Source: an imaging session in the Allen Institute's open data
# Fast motion, slow answer: depth and timing in layer 2/3 of a running mouse's visual cortex

When stripes raced across the screen in front of this mouse, one band of its visual cortex had little to say about them. At 150 µm below the surface, just one excitatory cell in 106 gave a strong, direction-dependent response. At 225 µm, directly underneath, more than a third did. The cells that answered took their time: their activity climbed for the whole two seconds of the stimulus, and seemed to get a head start if stripes of the same orientation had just been shown. A different set of cells fell silent throughout and fired when the stripes vanished.

Together with the responses to contrast and running, these observations suggest a circuit that meets a strong stimulus with widespread suppression, through which a few well-tuned cells emerge. The silencing was measured. That inhibition causes it is an inference, because no inhibitory cell was recorded.

## The circuit and the experiment

Layer 2/3 of primary visual cortex receives visual signals from layer 4 and the thalamus and passes them to higher visual areas. Its pyramidal cells fire sparsely and usually prefer one orientation or direction of motion. Three main classes of inhibitory cell regulate them. Parvalbumin cells inhibit their cell bodies, somatostatin cells inhibit their dendrites, and VIP cells release them by inhibiting the somatostatin cells.

The mouse, a four-month-old female, made the calcium indicator GCaMP6f in upper-layer excitatory cells of the Cux2 line. A two-photon microscope followed eight stacked planes, each 400 µm square, nominally from 75 to 250 µm deep, about 9.5 times a second for 63 minutes. The planes held 873 usable cells once likely double sightings were set aside.

There was no task. Striped patterns, or gratings, drifted in one of eight directions for two seconds, with one second of grey between them and an occasional blank trial. Two blocks varied contrast from 5% to 80% at a drift rate of 1 Hz. Two others varied drift rate from 1 to 15 Hz at 80% contrast. Six minutes of grey divided the session. Below, "slow" means 1–2 Hz (25–50 degrees per second) and "fast" means 8–15 Hz (200–375 degrees per second). Stripe width never changed, so speed and flicker rate cannot be told apart.

Response sizes are percentage changes in fluorescence. A "driven" cell is one whose response depended reliably on direction and exceeded 10% on trials not used to choose its best direction. An "active" cell is one in the middle of a large calcium transient that stands clear of the neuropil, the glowing mesh of axons and dendrites around it.

This mouse was a tireless runner. She ran for 82% of the session and covered about 1.1 km, so most of what follows describes the cortex of a moving animal.

## 1. The deeper cells carry fast motion

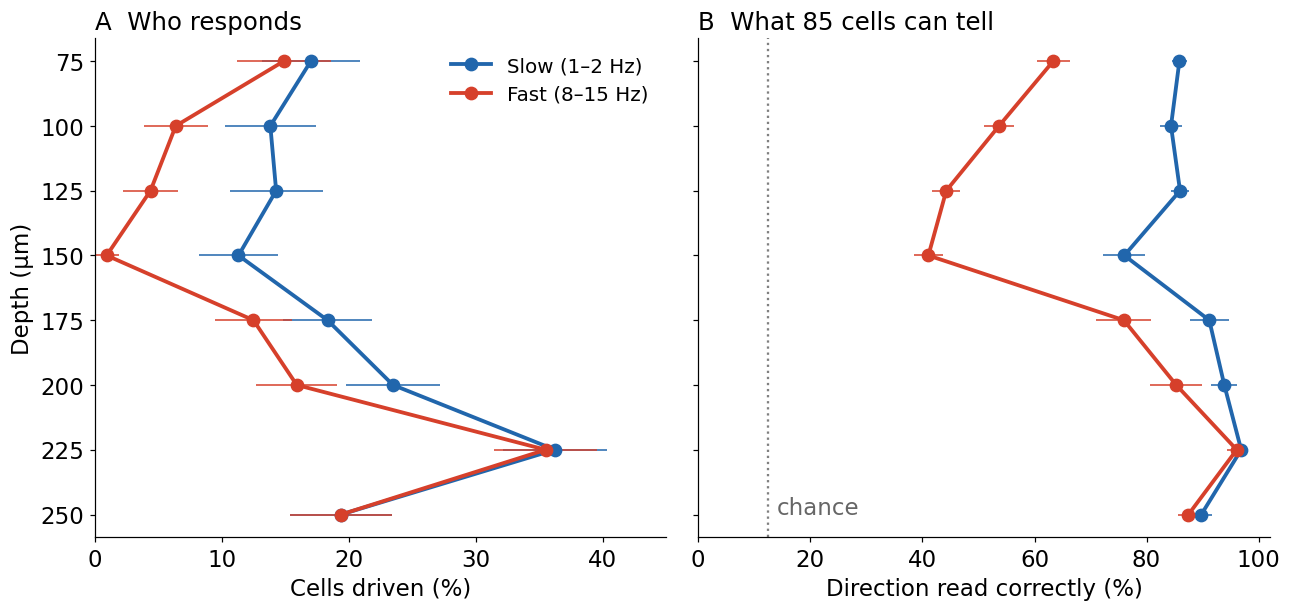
Fast gratings drove 21% of the cells at 175–250 µm (104 of 488) but only 4% of those at 100–150 µm (11 of 291). Slow gratings, shuffled among the same trials, were shared more evenly, at 25% and 13%. Of the 62 cells driven by fast gratings and not by slow ones, 55 lay at 175 µm or deeper.

The cells' messages differed accordingly. Eighty-five cells from any one plane identified the direction of a slow grating on 76–97% of trials, where chance is 12.5%. For fast gratings, the cells at 150 µm managed 41% and those at 225 µm managed 96%.

This was not a smooth gradient. The topmost cells, at 75 µm, did better than those just below them, with 15% driven by fast gratings, and the share fell again at 250 µm. Part of the pattern also reflects a general quietness of the upper planes. Yet among cells with plenty of clear transients, the deep advantage was still two- to threefold for fast gratings and at most 1.3-fold for slow ones. It held in both halves of the session and on all sides of the imaged patch. One caution remains: the upper and lower four planes were imaged by different beams, although their noise levels were similar.

Other work shows that responsiveness rises from layer 2 down to layer 4 (O'Herron et al., 2020, eNeuro) and that superficial layers hold more cells preferring slow drift than deep layers do (Muzzu and Saleem, 2021, Cell Reports). Here a sharp change occurred over 75 µm, apparently within layer 2/3. A plausible guess is that the deeper cells lie closer to thalamic and layer 4 inputs that can follow rapid change.

## 2. Fast responses build slowly, and repetition may help them

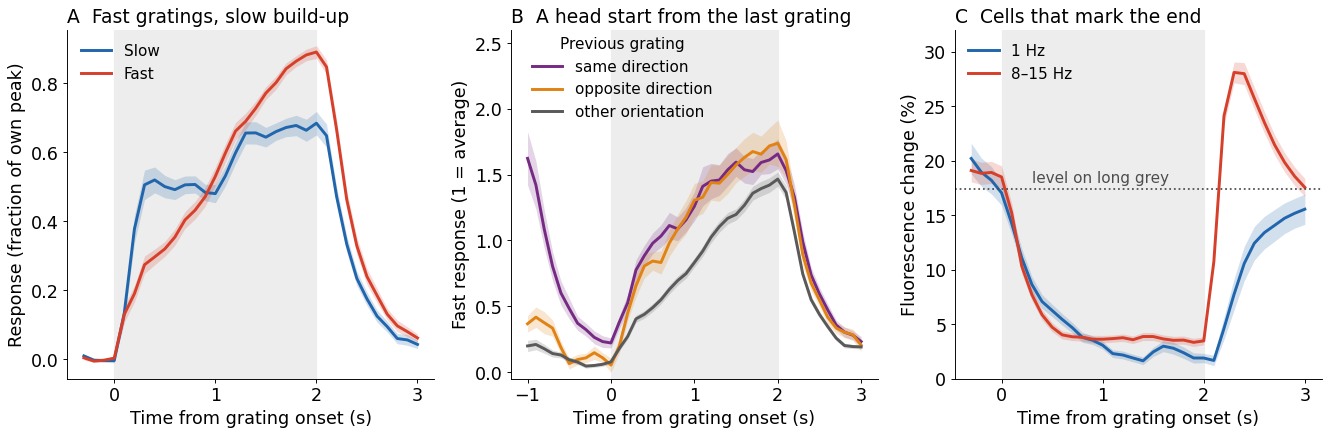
Sixty-one cells answered both slow and fast gratings with the same preferred orientation. They reached half their peak in a median of 0.3 s for slow gratings and 1.0 s for fast ones (panel A; grey shading marks the grating). Because these are the same cells, a sluggish indicator is an unlikely explanation. Allowing for the 0.4 s their glow took to fade, they met a slow grating with a burst and fired about as much in its last second as in its first half-second. A fast grating evoked no opening burst, and estimated firing roughly doubled. The climb occurred whether the mouse stood still or ran steadily.

Meanwhile the tissue as a whole dimmed. About half a second into a fast grating, mean fluorescence was 1.5 percentage points below its starting level, whereas a 1 Hz grating in the same blocks raised it by 0.7. Much of this dip came from the neuropil. But the undriven cells, two-thirds of the total, also fell quiet: the share active dropped from 1.2% to 0.3% and stayed there. The cortex was not blind during the dip, since the cells already conveyed the fast grating's direction on 77% of trials at 0.3 s, against 92% for slow gratings.

Something of the build-up seemed to survive the grey gap (panel B). When the previous grating had the same orientation, the fast response was 27% larger than after other orientations (95% interval 9–46%, 52 such trials). Ordinary adaptation predicts a smaller response. Leftover calcium is unlikely to be the cause, since a previous grating moving the opposite way, which excited these cells far less, worked at least as well. Cells that had stayed silent on the previous trial still gained 25%.

The effect was gone two trials later, and slow gratings showed no reliable gain (3%). It was one of several comparisons tried, and although similar in the two halves of the session it was statistically secure only in the first, so it needs repeating in other mice.

Many pyramidal cells in mouse visual cortex are known to sensitize during a strong stimulus, depending on their balance of parvalbumin and somatostatin input (Heintz et al., 2022, Nature Communications). One guess would explain both the climb and the head start. Fast stripes may recruit an inhibition that cares about orientation but not direction, tires over a second or two, and has not fully recovered when the next grating arrives.

## 3. Another set of cells fires when fast motion ends

Fifty-two cells, 6% of the total, rose reliably when gratings of 4 Hz or more disappeared (panel C above). Randomly chosen moments yielded no such cells. Most were suppressed by the stimulus itself: 47 of them sat below their grey-screen level while it lasted. Their mean signal, swelled by a few very active cells, fell from 17% on prolonged grey to 4% during the grating, then jumped to 28% within 0.3 s of its end. About half clearly overshot their grey-screen level, and the rest mainly returned to it.

A 1 Hz grating silenced these cells just as thoroughly, but afterwards they crept back over a second. Across the whole population, 47 cells marked the end of fast gratings and only 11 marked the end of 1 Hz gratings, with similar numbers of trials.

These cells were largely separate from the direction-coding ones. Only three of the 52 were driven by fast gratings, and only six cared which way the vanished grating had moved. They were equally common in the upper and lower planes, at 6% each. Their response persisted when the mouse stood still, at about two-thirds of its running size.

Cells in this area are known to respond when a grating unexpectedly stops drifting, more strongly during running (Muzzu and Saleem, 2021). Here the grating vanished, and always on schedule, so surprise seems unnecessary. Rebound from inhibition is a likely contributor. Since equally deep silences led to unequal rebounds, however, something else must depend on drift rate. It could be stronger inhibition hidden below the firing threshold, or an ending signal inherited from the thalamus.

## 4. High contrast wins at first, then low contrast takes over

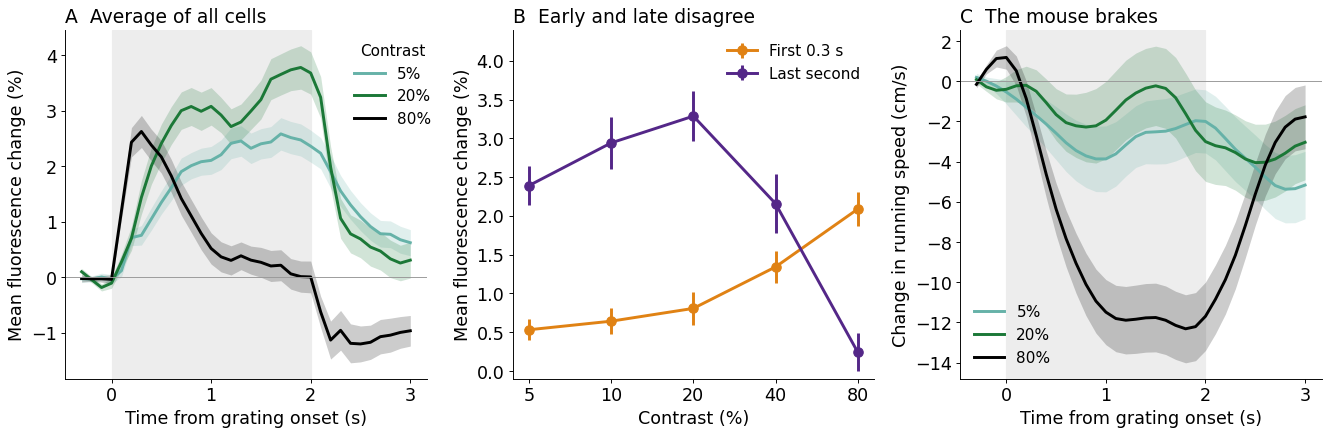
In the first 0.3 s the population behaved as expected. Its mean response grew with contrast, from 0.5% for the faintest grating to 2.1% for the strongest. By the last second the order had changed. The mean response was 2.4% at 5% contrast, 3.3% at 20% and only 0.2% at 80%. The 20% grating beat the 80% grating at all eight depths and in both contrast blocks.

The average overstates the collapse, because the neuropil followed the same course and leaks into each cell's signal. Counting only large transients, 3.7% of cells fired during the last second at 20% contrast, 2.6% at 80% and 1.2% on blank trials. By this count the faintest grating merely tied with the boldest.

The tuned cells did not collapse at all. Their first response to the 80% grating was already selective, 49% for the preferred direction against 3% at right angles, and it was as large in the last second. That grating drove more cells than 5–10% gratings did, 169 against 90, though the 20% grating drove nearly as many. What it removed was the background. Among undriven cells, the share active began falling within 0.3 s and sank from 1.0% to 0.2%, whereas at 20% contrast it stayed near 1%.

A preference for low contrast is known in this cell type. Under nearly the same stimuli, VIP cells respond at low contrast and somatostatin cells at high contrast (Millman et al., 2020, eLife). Somatostatin cells are therefore good candidates for silencing the background, though adaptation of the incoming signals could also make the average fade.

## 5. The gratings also slow the mouse

The viewing was passive, but the mouse reacted (panel C above). When an 80% grating appeared during a run, she slowed on 78% of occasions, on average by 11 cm/s from a starting speed of 39 cm/s. On blank trials she slowed on 54%, by 3 cm/s, and gratings of 20% contrast or less did no more than that. Braking began within about 0.3 s, and she sped up again when the screen turned grey. She did not get used to the strong gratings: she slowed by 6, 10, 14 and 12 cm/s in the four successive blocks.

Since running boosts visual responses, braking might have explained the weak late average at high contrast. It did not, because that weakness remained on trials when she kept her pace. Nor did the size of the cortical onset response reliably predict how hard she braked. The two look like parallel consequences of a strong stimulus. The braking may be an arrest reflex involving the superior colliculus, but that is a guess.

## 6. Starting to run excites the circuit more than running does

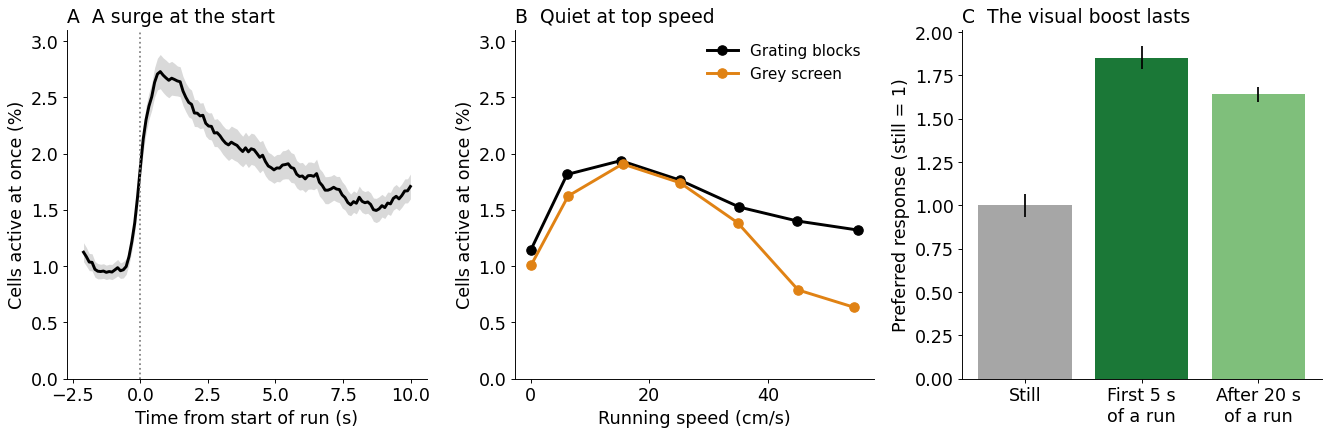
When the mouse set off after at least two seconds of rest, the share of cells active at once rose from 1.0% to 2.5%. It rose at 75 of 80 starts, including five of the six on prolonged grey. The surge then faded over about ten seconds. At the same speed of 20–35 cm/s, 2.3% of cells were active in the first five seconds of a run and 1.4% after twenty seconds. Brain movement is an unlikely source, since equally large downward deflections were about thirty times rarer.

Beyond a moderate pace, faster running brought less activity. On the grey screen, 1.0% of cells were active at rest, 1.9% at 10–20 cm/s and 0.6% above 50 cm/s, though the last figure rests on only half a minute of data. The grating blocks showed a milder version of the same hump.

The boost to vision faded only partly. Driven cells answered their preferred high-contrast grating 1.85 times as strongly early in a run as on the 58 trials at rest, and still 1.64 times as strongly after twenty seconds. A long, fast run thus left the circuit with a quiet background and strong tuned responses.

Two known signals have matching time courses. Noradrenaline axons in cortex become active around the start of walking and then decay, while acetylcholine axons stay active throughout (Reimer et al., 2016, Nature Communications). The first might produce the surge and the second the lasting boost. Neither was measured here, and eye movements at the start of a run could also contribute.

## 7. Eight well-chosen cells are enough

Direction was easy to read from this circuit. For 1 Hz gratings at 80% contrast, 20 random cells gave the right answer on 55% of trials, 50 cells on 82% and 100 cells on 96%. Just eight cells, the best for each direction in one half of the session, also scored 96% in the other half. Even at 5% contrast, the full population reached 81%. A few sharply tuned cells thus suffice, but the message is repeated widely. A hundred cells that this grating did not drive still scored 79%, and the neuropil around 100 random cells scored 94%.

Running speed was less plainly written. The signals of 100 cells explained 28% of its variation, and those of all cells 53%; their large transients alone explained 7% and 38%. The neuropil alone explained 52%, so some of the speed signal may be diffuse input, blood flow or tissue movement.

The direction code barely changed over the hour. Of 115 cells well tuned in the first half, 109 preferred the same orientation in the second. Their strength was less constant: preferred responses to the 1 Hz, 80% grating fell by 17%, while those to fast gratings fell by 8% and those to faint gratings hardly at all. The mouse rested more towards the end, which accounts for the fall with fast gratings. The 1 Hz fall persisted on running trials and may be mild habituation.

## 8. Two unusual cells at the top of the layer

One cell at 75 µm turned its preferred orientation through a right angle. For 1 Hz gratings of 5–40% contrast, it gave a 118% response to one diagonal and 9% to the other. For fast gratings the figures were 6% and 128%. At 1 Hz and 80% contrast it barely answered either diagonal. The switch appeared in both halves of the session, and the cell looked like a single pyramidal body, although a hidden second source cannot be excluded.

Such behaviour was rare. Of 60 cells tuned to both faint and fast gratings, 55 kept their orientation to within 30 degrees. Mouse cortical cells can switch their preferred axis of motion for fast dots, which smear into streaks (Tohmi and Cang, 2022, iScience), but gratings do not leave such streaks. This cell may instead receive two differently tuned sets of inputs, one slow and one fast.

Another cell in the same plane was an almost pure detector of endings. It stayed near 6% during rapid gratings, then leapt to an average of 220% when a 15 Hz grating vanished. It fired after 85% of those gratings and after only about 5% of faint ones.

## What this adds up to

In this one mouse, what layer 2/3 reported depended on depth and on the moment. Strong slow gratings evoked a prompt, lasting answer in the tuned cells. Fast gratings evoked a gradual climb in mostly deep cells, and a burst in other cells at the end. Both quietened the remaining cells for as long as they lasted. Broad inhibition, which tuned cells overcome at once for slow stimuli but only gradually for fast ones, would account for much of this. Recording somatostatin and parvalbumin cells at these depths under the same gratings would test that idea directly.

